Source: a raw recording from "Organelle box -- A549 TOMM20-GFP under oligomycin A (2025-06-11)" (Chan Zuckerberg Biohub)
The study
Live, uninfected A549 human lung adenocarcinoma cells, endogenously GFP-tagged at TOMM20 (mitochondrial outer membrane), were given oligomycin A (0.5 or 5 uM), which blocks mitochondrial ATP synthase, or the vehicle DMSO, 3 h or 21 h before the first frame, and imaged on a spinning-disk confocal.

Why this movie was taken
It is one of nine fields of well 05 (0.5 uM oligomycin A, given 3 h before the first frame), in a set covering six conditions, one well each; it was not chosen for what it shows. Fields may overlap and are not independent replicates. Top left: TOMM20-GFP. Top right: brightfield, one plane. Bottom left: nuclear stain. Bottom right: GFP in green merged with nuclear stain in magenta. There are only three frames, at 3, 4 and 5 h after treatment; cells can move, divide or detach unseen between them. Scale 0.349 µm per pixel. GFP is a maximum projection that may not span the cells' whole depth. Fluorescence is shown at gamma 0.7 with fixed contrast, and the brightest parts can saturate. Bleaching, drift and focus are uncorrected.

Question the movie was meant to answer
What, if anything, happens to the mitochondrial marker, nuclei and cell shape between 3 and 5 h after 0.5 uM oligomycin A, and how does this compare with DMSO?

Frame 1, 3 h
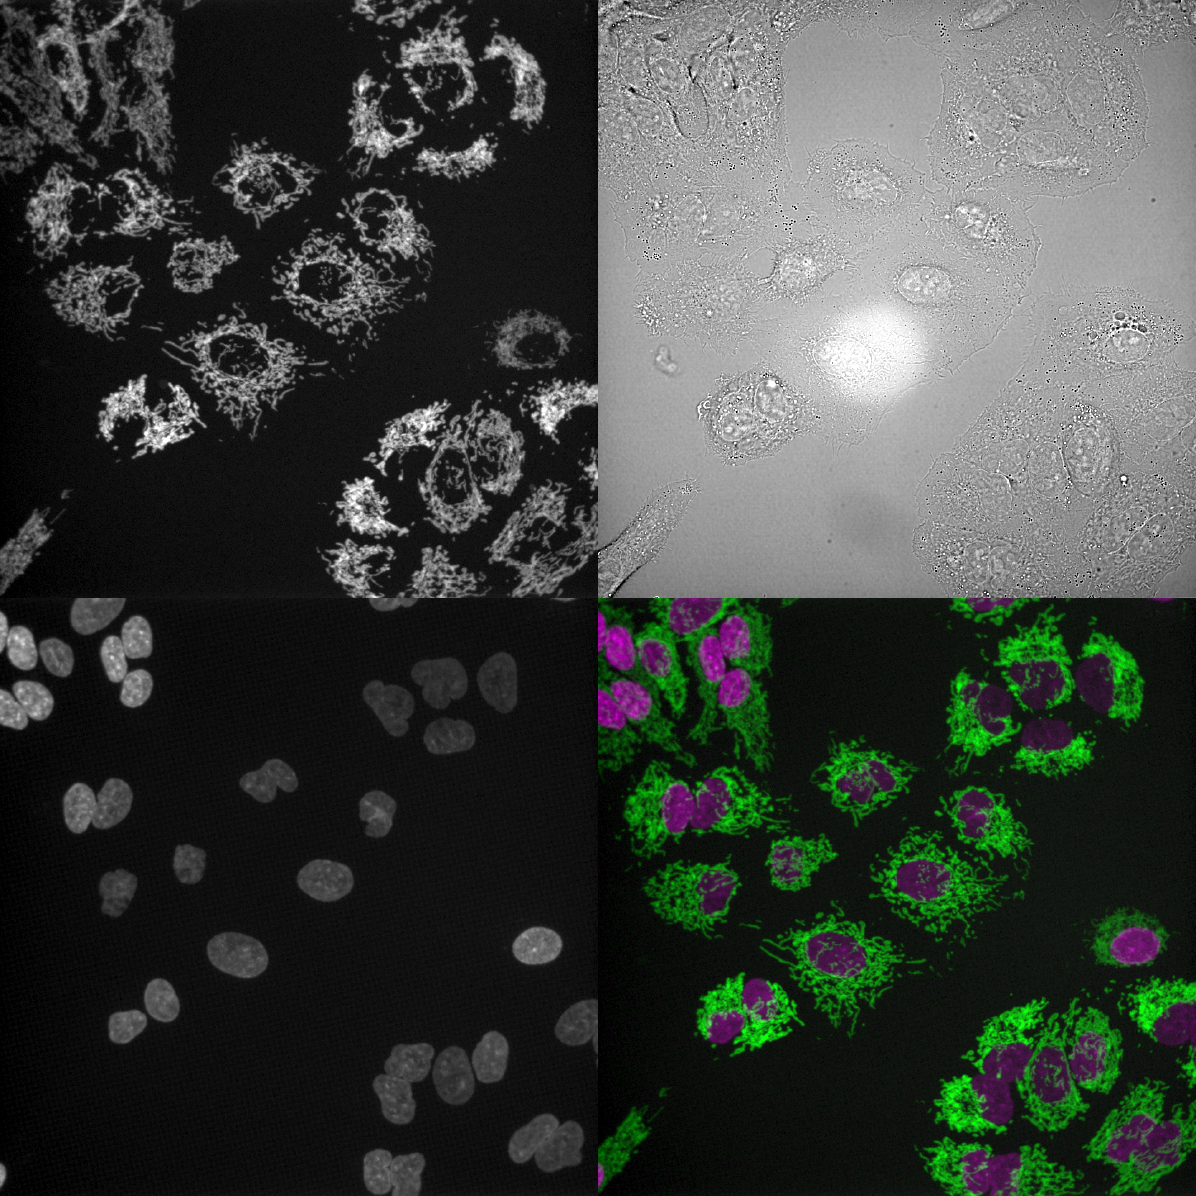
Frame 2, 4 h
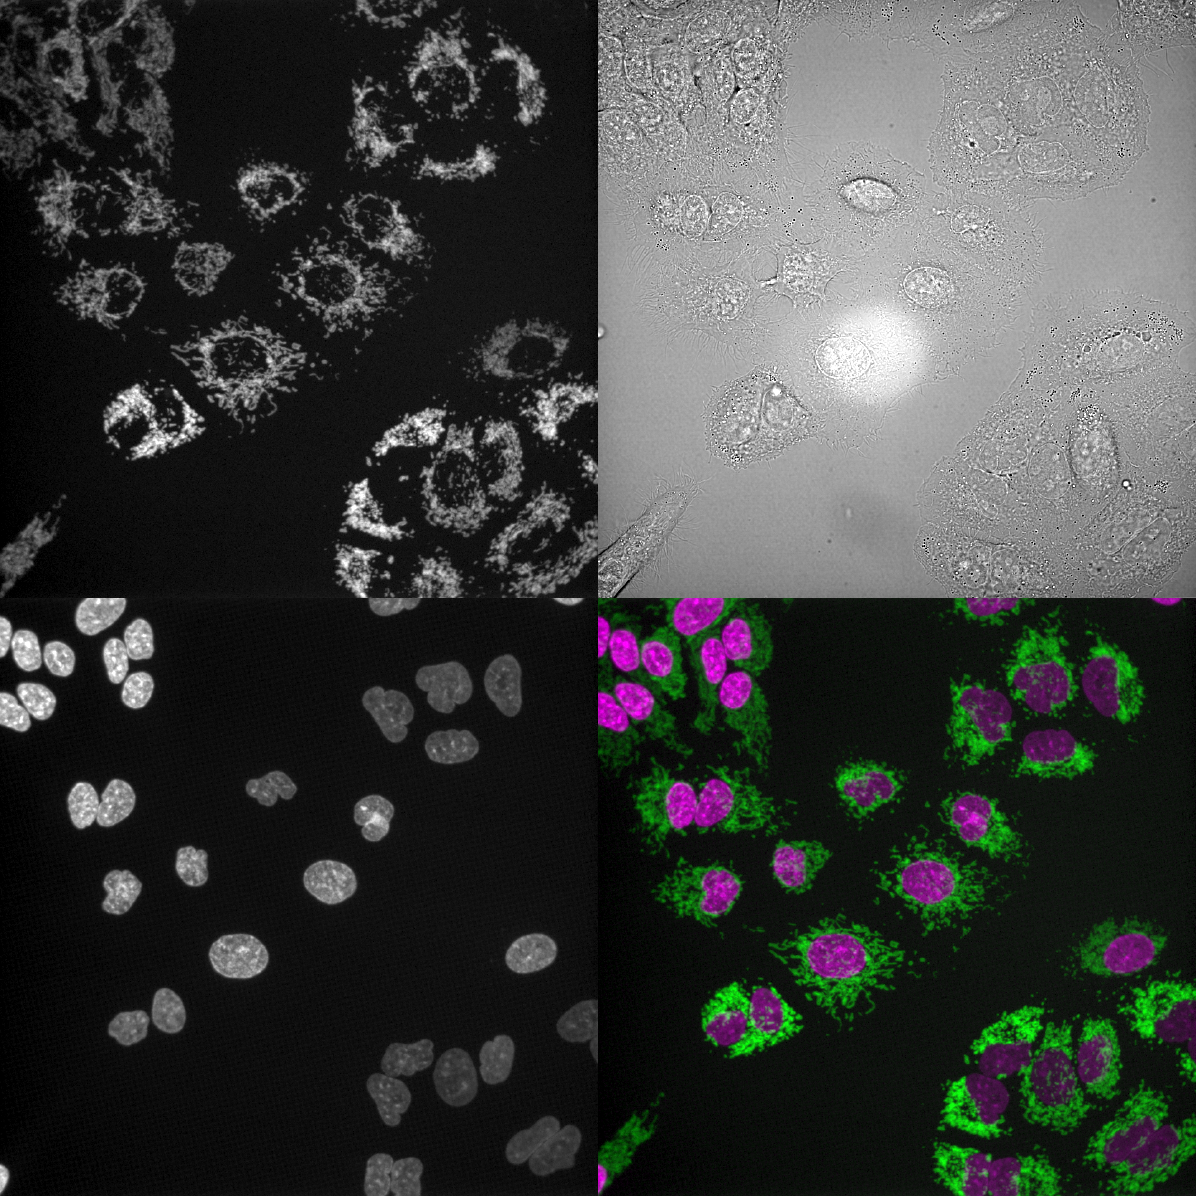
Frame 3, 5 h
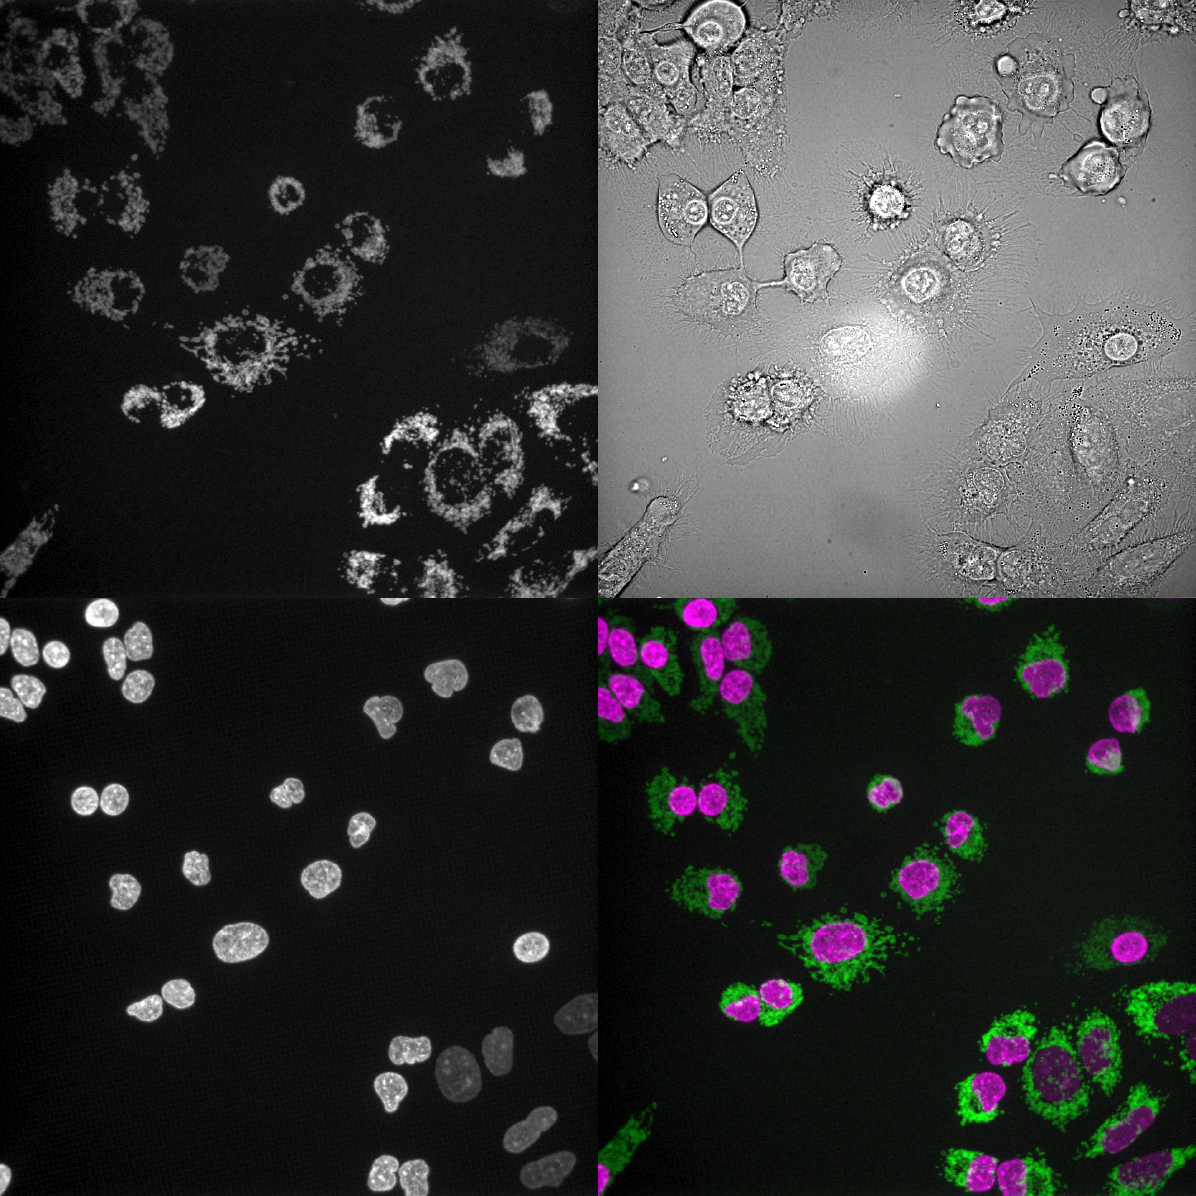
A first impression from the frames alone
Collapse and dye rise start at the free rim of a colony and spare its interior. Seen: at 3 and 4 h all nuclei in this colony are similarly dim. By 5 h those along the rim facing the gap are bright, smaller and more compact, and their cells look drawn in, while immediate neighbours deeper in the colony stay dim, large and spread. This gives spatial order to the divergence already noted. Inference: cell contacts, lower membrane exposure or shared metabolites and junctional coupling may protect interior cells, or losing adhesion at the free edge may trigger the dye rise. The edge of the field cuts the colony, so 'interior' is only apparent. A purely optical left-right boundary fits poorly, because bright collapsed cells also lie further right, higher in the field.

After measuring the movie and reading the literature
Outer cells contract first in one colony
In one small colony of drug-treated lung cells the four cells facing open space shrank and their nuclei brightened before their five neighbours did, but across other cells edge position did not predict brightening and only weakly and unreliably went with shrinkage.

The decisive tests cannot be run here: true distance to a stitched colony edge, replicate wells, shorter intervals and an unilluminated control. What can be tested gives a split answer.

The event is real in one colony. Nine nuclei are similarly dim at 3 and 4 h. By 5 h the four facing the bare area are about three to four times brighter, the two fully in frame have lost about a third of their area, and brightfield shows the cells drawn in, leaving retraction fibres. The other five stay dim, though their mitochondria also fragment. The same nuclei seen in two overlapping fields differ by only 10-16%. Neither that, saturation, nor the fixed display scaling makes a three-fold step. GFP is a maximum projection, the nuclear panel's depth handling is not stated and the brightfield is one plane, so rounding could change projected area and mean brightness; it cannot alone explain a field-wide 2.2-fold rise in integrated dye. Three hourly frames can hide a short lag.

The edge rule for dye fails. Leaving out the colony that prompted it, 27 of 34 exposed and 12 of 18 enclosed nuclei are bright at 5 h in the four 0.5 uM fields (p 1.0). In the upper-left colony enclosed nuclei are bright too.

The edge rule for shrinkage is open. Exposed nuclei shrank below three quarters of their area in 23 of 34 cases against 5 of 18 enclosed ones (p 0.065 without the discovery colony, 0.013 with it). Other cuts give p 0.12-0.52, one well-sampled field shows nothing (1 of 9 against 1 of 8), and two fields have only one or two enclosed nuclei. All are from one well. In DMSO area does not follow exposure (rho 0.02), but there are only three edge nuclei and shrinkage is rare, so it is a weak control.

Patchy timing is the safer account. Neighbouring nuclei tend to change together, and dye at 4 h slopes across the main field (76% of variance), with this colony the laggard end. The slope does not predict who switched inside the colony. Dye brightening is not specific to oligomycin: 42% of DMSO nuclei (n=43) more than double, but only 7% also shrink, against 54-73% in three 0.5 uM fields and 10% in the fourth. Extra light may contribute: two fields overlap and lose more GFP there, but dye rise is no greater in the few cells involved, and this colony keeps GFP equally at rim and centre.

No paper accompanies the record. The closest opened, PMC10912784, shows edge-biased interferon responses. Any role of contacts, membrane exposure or metabolites here is untested.

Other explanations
1. Edge position favours contraction, not dye rise (about 20%). For: (a)-(c) above. Against: depends on the cut, 12 definition-by-cut combinations were tried uncorrected, 001002 shows none (1/9 v 1/8), and outer cells have more room to retract.
2. Light dose or phototoxicity (about 10% for this split, about 30% as a contributor to field-scale patterns). For: 001001 and 002001 overlap by about 198 x 503 px (r 0.93-0.98) and total GFP falls more there (5 h/3 h 0.37 v 0.67; 0.46 v 0.62); in main 7 of 8 sampled cells outside the cluster drop to 0.47-0.63 while all 9 in it keep 0.87-1.12. Against: dye rise in the overlap is 1.9- to 4.1-fold versus 3.2-3.3 outside (2-3 nuclei per field, partly the same cells); GFP loss is confounded with contraction; rim (0.95-1.04) and interior (0.87-1.12) keep GFP alike. Main's own neighbours could not be registered.
3. Illumination, saturation, focus (under 5%): same places were dim one hour earlier; overlap agreement 10-16%.
4. Compaction alone concentrates dye: not sufficient; median integrated dye rises 2.2-fold in main and 15 of 26 nuclei rose over 1.5-fold by 4 h at over 0.9 of their area. But in 001002 integrated dye barely changes (1.05) and in 5 uM it falls (0.65).
5. Failing ATP-dependent dye efflux or higher permeability: untested; concerns dye, not edges.

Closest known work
Nearest opened: PMC10912784 (passages): epithelial colony-edge and isolated cells respond more to interferon than embedded ones, because receptors are basolateral. Same edge/centre geometry; different stimulus, readout and cause. What would be new is edge-first contraction under oligomycin, which is not established here. PMC4585749 (search listing only): hESC colony edges have distinct actin and traction and differentiate first; no drug or death. PMC3206937 (opened, passages): glycolysis inhibition lowers ATP and abolishes Hoechst 33342 exclusion; other drug, no spatial data. PMC11468280 (opened, passages): Hoechst live imaging; authors cannot exclude phototoxicity above 4x. PMC3599614 (opened, passages): no evident Hoechst toxicity over 6 h in neurons; no edge data. PMC6255871 (search listing only): oligomycin in glioma cells; not about edges.

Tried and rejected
Gap-distance mask: caught only 2-16% of area, so neighbour-free angle was used. That angle looks 60 um out while the border exclusion is 20 um, so nuclei near the frame can be miscalled as edge. A first conclusion, that edge position predicts nothing, was withdrawn after the shrinkage tests in checks. Fast signals go both ways: 3-4 h dye rise is lower in exposed nuclei in 5 uM (r -0.44, p 0.008; inner only -0.33, p 0.07). Dye ratio is capped in nuclei already bright at 3 h, so final intensity was tested too. Registration of main to three sister fields gave no trustworthy match; 001001/002001 was the positive control. The simulated power in a check assumed a large 1.6 log2 effect and half edge cells, so does not exclude a weak one. All 5 openings used; 21 h wells not examined. Not run: stitched distance to true colony edge, shorter intervals, replicate wells, dark control.

